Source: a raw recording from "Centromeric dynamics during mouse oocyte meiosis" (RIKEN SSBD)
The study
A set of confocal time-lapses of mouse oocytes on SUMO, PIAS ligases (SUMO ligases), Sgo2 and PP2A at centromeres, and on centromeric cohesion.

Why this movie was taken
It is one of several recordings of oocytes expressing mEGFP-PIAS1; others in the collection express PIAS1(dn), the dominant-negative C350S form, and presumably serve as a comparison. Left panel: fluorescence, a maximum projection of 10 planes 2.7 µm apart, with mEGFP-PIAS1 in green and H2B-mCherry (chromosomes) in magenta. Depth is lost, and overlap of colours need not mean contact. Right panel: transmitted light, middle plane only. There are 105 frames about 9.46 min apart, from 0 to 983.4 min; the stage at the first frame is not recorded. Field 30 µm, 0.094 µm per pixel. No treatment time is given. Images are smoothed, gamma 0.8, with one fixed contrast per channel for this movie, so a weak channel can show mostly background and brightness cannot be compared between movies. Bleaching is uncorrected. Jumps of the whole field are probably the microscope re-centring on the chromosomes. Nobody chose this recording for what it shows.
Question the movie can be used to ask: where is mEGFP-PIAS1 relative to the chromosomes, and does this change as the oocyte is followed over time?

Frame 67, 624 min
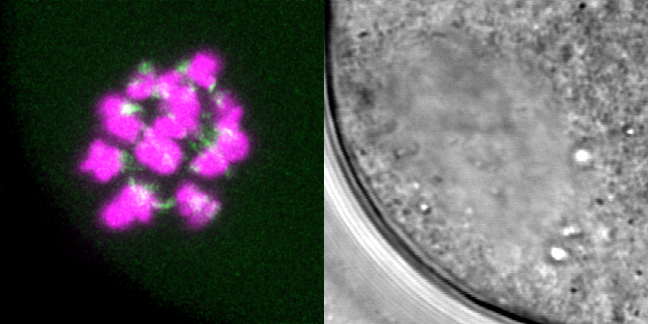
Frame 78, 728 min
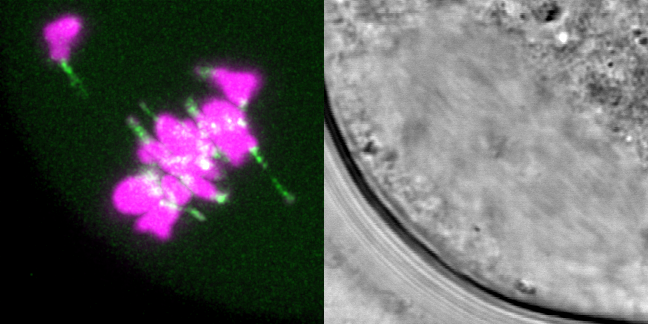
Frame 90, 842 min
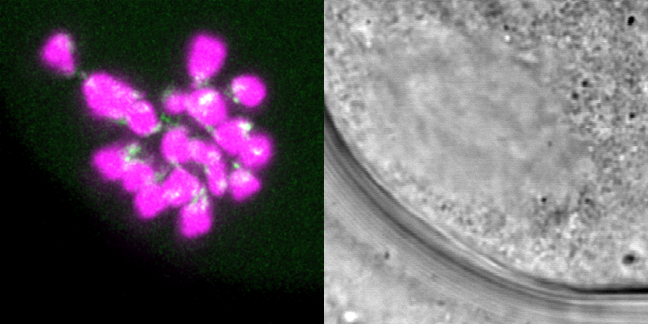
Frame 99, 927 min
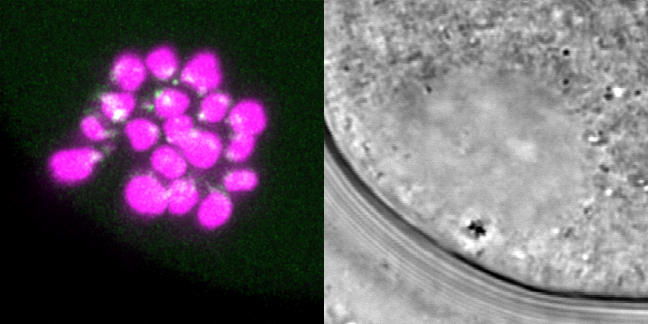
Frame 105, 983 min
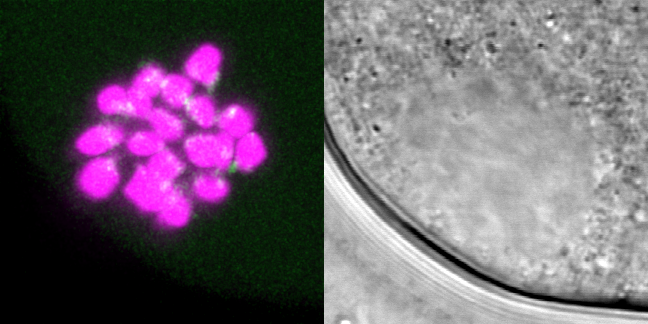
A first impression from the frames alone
Beaded mEGFP-PIAS1 threads run along the spindle axis without visible H2B. Frames: from 728 to 785 min thin beaded PIAS1 threads several micrometres long run parallel to the fibrous texture, one trailing from the outlier toward the plate and one leaving the far side of the plate. H2B-mCherry is not visible along them although the chromosome bodies are very bright in that channel. The two threads are roughly parallel but offset, so they are not one continuous line through the plate. At 756 min a second short beaded track lies near the outlier's thread. Established: in other systems PIAS ligases SUMOylate topoisomerase II at centromeres, and ultrafine DNA bridges lack histone signal. Inference: the carrier could be strongly stretched, histone-poor pericentromeric DNA, drawn-out kinetochore material, or kinetochore microtubules. The far-side thread, which has a free end toward the pole, fits a bridge between two chromosomes poorly, so the two threads may differ in nature. The background does not predict a SUMO ligase on such structures.

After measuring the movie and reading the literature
Centromere chromatin perhaps drawn into PIAS1-coated threads
In 2 of 4 filmed mouse egg cells given extra PIAS1, thin PIAS1-rich threads up to about 8 micrometres long extended from a few chromosomes, and turning up the DNA-marker channel showed sparse chromatin in them, so they look like over-stretched chromosome ends, although no centromere marker was filmed to prove it.

No centromere, DNA-satellite, microtubule or mEGFP-only control was filmed, so what the threads are made of is inferred and what causes them is untested.

Mouse chromosomes carry their centromeres at one end, so the tip facing the pole is normally the part being pulled. In this oocyte, with no anaphase up to 983 min, mEGFP-PIAS1 becomes focal on the chromosomes between frames 49 and 57. Some 20 frames later two conspicuous threads lie along the spindle axis: one leaves the far side of the plate toward a pole, 5-8 µm in projection; the other trails 3-7 µm from the outlying chromosome toward the plate. Most segments stand well above parallel control lines and the threads last about 12 frames. That part of the observation holds.

The claim that H2B is absent does not. At raised red gain the far thread shows an H2B dot at or near its tip in 11 of 11 frames viewed, and faint broken H2B lies along the outlier thread. The numbers are less tidy: tip red exceeds the 95th percentile of controls in 5 of 8 traced frames, the far end of the outlier thread in 4 of 8, and mid-thread is often at background. Red and green correlate, but their ratio changes several-fold along one thread, so bleed-through alone does not make the dot.

Clear threads occur in 2 of 4 PIAS1 oocytes: this one and L12, there after anaphase I and with dim H2B in 7 of 7 readable frames viewed. L7 is doubtful and L5 has none in green. The 2 dominant-negative oocytes show none, but their protein is not focal and could not label a thread. Threads are clearest where PIAS1 is brightest, so dim ones may be missed; and most PIAS1-marked chromosomes are not drawn out, so focal PIAS1 is not sufficient.

The best reading is over-stretched pericentromeric chromatin carrying PIAS1, about 70% (60% for the outlier thread, which could be a DNA bridge). The 2.7 µm maximum projection can create beading, hide attachment and join depths, so beading and continuity are not established; it is unlikely to create a straight line lasting a dozen frames.

Nearest known is stretched centromere chromatin in LSH-null mouse oocytes at meiosis I, with related cases in ATRX-depleted zygotes and fly oocytes. Left as new is a live view with a SUMO ligase on the threads, in two oocytes. The probable source paper (Ding et al. 2018) could not be read and may show it.

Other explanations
1. PIAS1 on kinetochore fibres or drawn-out kinetochore protein without DNA: about 12%, and not excluded for mid-thread. For: axis-parallel, mid-thread H2B near background. Against: tip dot and H2B beads; only a few threads, no general spindle label.
2. Ultrafine or catenated DNA bridge between sister centromeres or chromosomes: about 12%, most open for the outlier thread. For: H2B-poor; PIAS-gamma directs topoisomerase II to centromeres in human cells. Against: far thread ends free with an H2B dot. PICH and BLM not imaged. May overlap with the main reading.
3. Ordinary stretched chromatin with proportional H2B: about 4%. Against: R/G differs several-fold within one thread, though body H2B is clipped.
4. Artefact as the whole explanation: about 2%. The threads persist about 12 frames and recur in L12. No mEGFP-only control exists here.
PROJECTION AND PROCESSING: a maximum projection of planes 2.7 µm apart can join spots from different depths into an apparent line, hide where a thread attaches, shorten it, and make a tilted continuous thread look beaded. Beading and attachment are therefore not established. Smoothing and gamma affect weak H2B values. A straight line that persists and lengthens over many frames is unlikely to be a chance overlay.

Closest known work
NEAREST: PMC7478982 (opened at passages): LSH-null mouse oocytes; at meiosis I, sister kinetochores fragment and stretch into fibres, and bivalents show CREST-marked stretched chromatin fibres. Same: stretched centromere chromatin in mouse meiosis I. Left as new: seen live, without LSH loss, and with a SUMO ligase on the threads (2 of 4 oocytes).
PMC2944790 (opened at passages): ATRX knockdown; excessive stretching and breaks of satellite heterochromatin in zygotes. Differs: stage, no PIAS1.
PMC2615114 (opened at passages): Drosophila oocytes; heterochromatic threads with Incenp and Aurora B link separated achiasmate homologues. Differs: organism, homologue pairs, no SUMO ligase.
PMC4207608 (abstract only): Top2 needed to separate such heterochromatin in fly oocytes.
PMC1762334 (opened at passages): PIAS-gamma directs topoisomerase II to centromeres in human cells. Differs: depletion, mitosis, no threads in the passages read.
PMC12436617 (opened at passages): cites Ding 2018 for SUMO and PIAS in pericentromeric cohesin maintenance.
PMC9194678 (opened at passages): SUMO on pericentromeric heterochromatin in mouse oocytes.

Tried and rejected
The detector of small H2B satellites fired in all six movies (36-64 frames each), including dn and frames without threads; it separates nothing, so absence of H2B threads in L5 and dn rests only on frames viewed, and for L5 is untested. The green-thread detector also fired on early frames (L1 3; L12 3-11; L7 8-9) and missed faint L12 threads seen by eye; it is used for timing in L1 only. Bleed-through alone rejected for the tip dot, not fully for weaker signals. Elastic recoil after frame 86 was not measured because the plate tilts at the same time. Clipping prevents an H2B-per-PIAS1 ratio for bodies.

